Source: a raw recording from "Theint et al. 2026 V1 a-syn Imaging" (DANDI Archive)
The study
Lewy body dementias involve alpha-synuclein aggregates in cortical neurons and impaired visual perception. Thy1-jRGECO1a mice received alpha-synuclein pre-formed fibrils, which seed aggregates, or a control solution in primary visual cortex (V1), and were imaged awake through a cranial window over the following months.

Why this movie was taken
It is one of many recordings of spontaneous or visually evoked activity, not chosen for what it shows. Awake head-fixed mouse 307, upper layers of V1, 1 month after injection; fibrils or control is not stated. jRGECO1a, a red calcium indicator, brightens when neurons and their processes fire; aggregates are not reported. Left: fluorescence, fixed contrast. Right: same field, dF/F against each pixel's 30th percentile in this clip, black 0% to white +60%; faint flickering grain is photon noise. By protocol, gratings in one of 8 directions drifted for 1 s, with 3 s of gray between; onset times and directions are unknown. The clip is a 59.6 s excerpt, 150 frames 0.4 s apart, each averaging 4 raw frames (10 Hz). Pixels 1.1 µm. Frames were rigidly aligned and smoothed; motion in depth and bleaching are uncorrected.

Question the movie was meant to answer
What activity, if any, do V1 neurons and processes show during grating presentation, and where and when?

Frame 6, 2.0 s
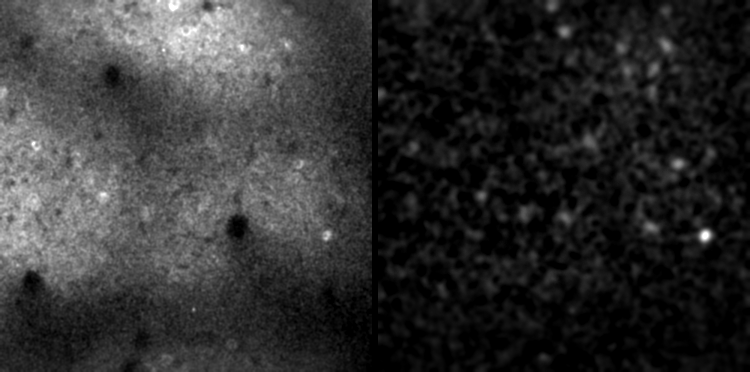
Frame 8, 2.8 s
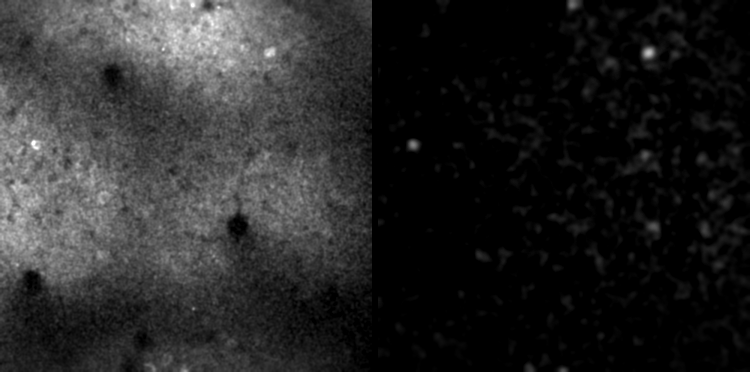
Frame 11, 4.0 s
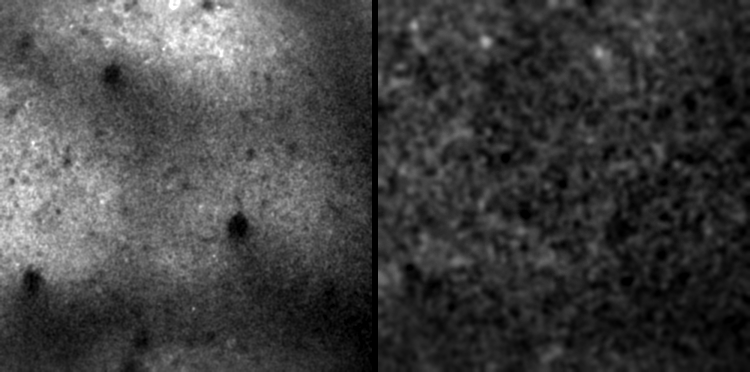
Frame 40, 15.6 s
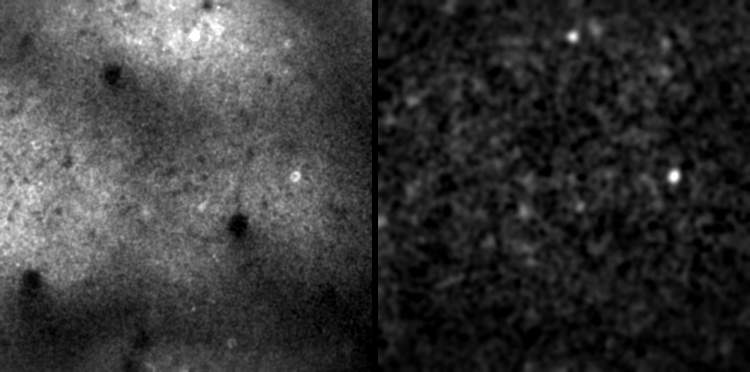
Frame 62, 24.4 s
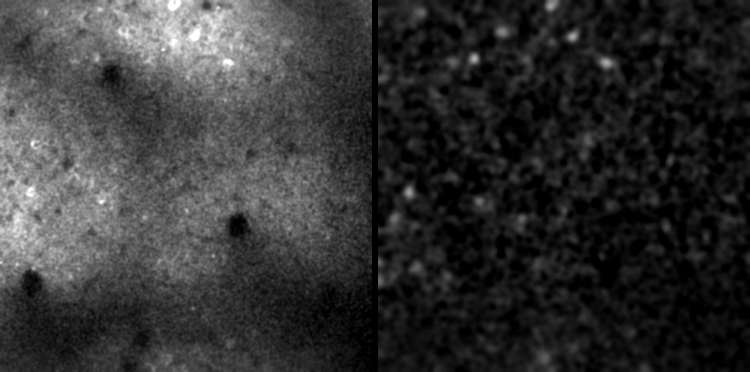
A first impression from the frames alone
One neuron repeatedly fires about 1.2 s after the field-wide neuropil peak, a candidate offset or delayed response. The frames suggest the same soma is bright at 1.6, 37.2 and 45.6 s. Each time is about 1.2 s after a neuropil peak (0.4, 36.0, 44.4 s), while the shared signal is low. It is also bright across 49.2 to 50.8 s, after the 48.4 s peak. The indicator decays too fast for this to be leftover onset calcium, so the cell must spike late. If the neuropil peak marks grating onset, this lag is close to the end of a 1 s grating, so an OFF or rebound response is possible (inference). The notes treated these flares as separate unassigned bursts. Activity at 2.4 and 52.0 s does not fit the lag, so the locking is incomplete.

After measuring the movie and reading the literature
One visual neuron fires late in some trials
In a mouse watching moving stripes, one visual-cortex cell was silent in 10 of 15 four-second stimulus cycles, but in four of its five bursts it switched on at the same late moment, about one second after the rest of the field lit up; this is too few to tell a response to the end of the stripes from chance.

What a test of this claim needs, grating times and directions, is not in the file, and two of the broader statistical tests came out against it. With that said first, here is what is there.

The neuron is real. A ring-shaped soma beyond the central vessel brightens by about 35-47% in four episodes, at the same pixels, while two close neighbours fire at other times. The image neither shifts nor loses focus then. The first reader identified it correctly.

The timing is real but needs correcting. The whole field brightens on a 4.0 s cycle, as 1 s of grating plus 3 s of gray would give. Four of the cell's five onsets fall in one 0.4 s bin of that cycle. The start is 0.8-1.2 s after each cycle's neuropil peak, and the maximum 1.2-2.0 s after it. The fifth, at 52.0 s, is the strongest, falls on the next neuropil rise and ends a bout of about 3 s. The cell has no burst in 10 of 15 cycles.

It is very unlikely to be leftover calcium: the subtracted trace sits near baseline before each jump, and the indicator halves in 110-180 ms in such mice.

Whether the grating caused it is undecided. By chance, four of five onsets share a bin with probability 0.003-0.006 in one cell, but in at least one of the cells tested with probability 0.03-0.13, depending on threshold and null. The coincidence disappears at stricter thresholds. Rotating each trial gives p 0.20, and by vector strength the cell is 5th of 43, family-wise p 0.77. The active cycles share no ON-cell pattern, though that test is weak. In its favour, none of 40 cells in the spontaneous movie meets the criterion, and the same method finds ordinary onset cells in the grating movies.

If the neuropil rise marks grating onset, which is inference, the cell starts near the grating's end. I put chance at about 42%, a stimulus-selective late or offset response at 40%, and a late onset response at 16%.

Processing does not make the rise, which is in the raw panel. But 0.4 s averaging blurs offset against late onset, and the excerpt holds only 15 of about 37 trials.

No comparable late cell appeared in the other four movies; two had almost no usable cells. The source paper could not be opened. The nearest paper I opened, PMC4537103, describes delayed, selective firing after grating flashes in awake mouse V1 and calls OFF responses well known. At best this is one more example of a known kind.

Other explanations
1. Spontaneous bouts sharing a phase by chance, about 42%, as likely as the best explanation. For: 5 onsets only, 1 cell picked from many, p 0.20 and 0.77 in the broader tests, 3 s bout. Against: family-wise p 0.03-0.13 for same-bin onsets; 0 of 40 in the spontaneous movie.
2. Late onset response during the grating (stripe reaching the receptive field, slow build-up), about 16%. For: grating times are unlogged and 0.4 s averaging leaves about half a second of ambiguity. Against: the consistently locked cells in this field mostly start at phase 0-0.4 s.
3. Leftover onset calcium, about 1%: before each jump the subtracted trace is within 2 SD of baseline; published half-decay in Thy1-jRGECO1a V1 is 110-180 ms (PMC6181368).
4. Focus, motion, subtraction of falling neuropil, or display processing, about 1%; the right panel's baseline cannot add a rise that is present in the raw left panel.

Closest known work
Nearest, opened: PMC4537103 (passages). Awake mouse V1 layer 2/3; 50 ms grating flashes evoke late, orientation-selective firing at 0.4-2 s; it calls OFF responses well known and shorter. Same: delayed firing in a subset of cells. Differs: flashes, and no clear late field potential for flashes over 200 ms; here 1 s gratings by protocol. Left as new: only that 1 cell in this recording may do so.
PMC6181368 (opened, passages): Thy1-jRGECO1a mice; half-decay 110-180 ms. No late responses in the passages read.
PMC8655498 (opened, passages; abstract): V1 cells respond when a drifting grating unexpectedly stops. Differs: motion stops rather than grating replaced by gray.
PMC9072422 (not opened): ON/OFF domains in mouse V1, for luminance.

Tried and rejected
Late onsets as a population event: 30 in the 1.2 s bin against 23 expected, not beyond counting noise. Shared direction inferred from ON-cell patterns: none. Grating onset from raw frame numbers: neuropil-peak phase differs between grating recordings (2.65, 0.25, 3.25, 3.35 s), so no common trigger can be assumed. Late-locked class: 4 of 76 cells prefer phases 2.4-3.2 s at p<=0.01, about 0.8 expected over all phases, 2 of 124 at any phase in the spontaneous movie; a lead at a different phase from this cell, not followed. Positive control: a two-bin criterion at threshold 4.5 finds this cell and 3 onset-phase cells here, 7 cells in the 4-month grating movie and 0 of 40 in the spontaneous one, so the measure does detect locking; with two bins the family-wise chance is 0.5 and this cell alone is not significant.

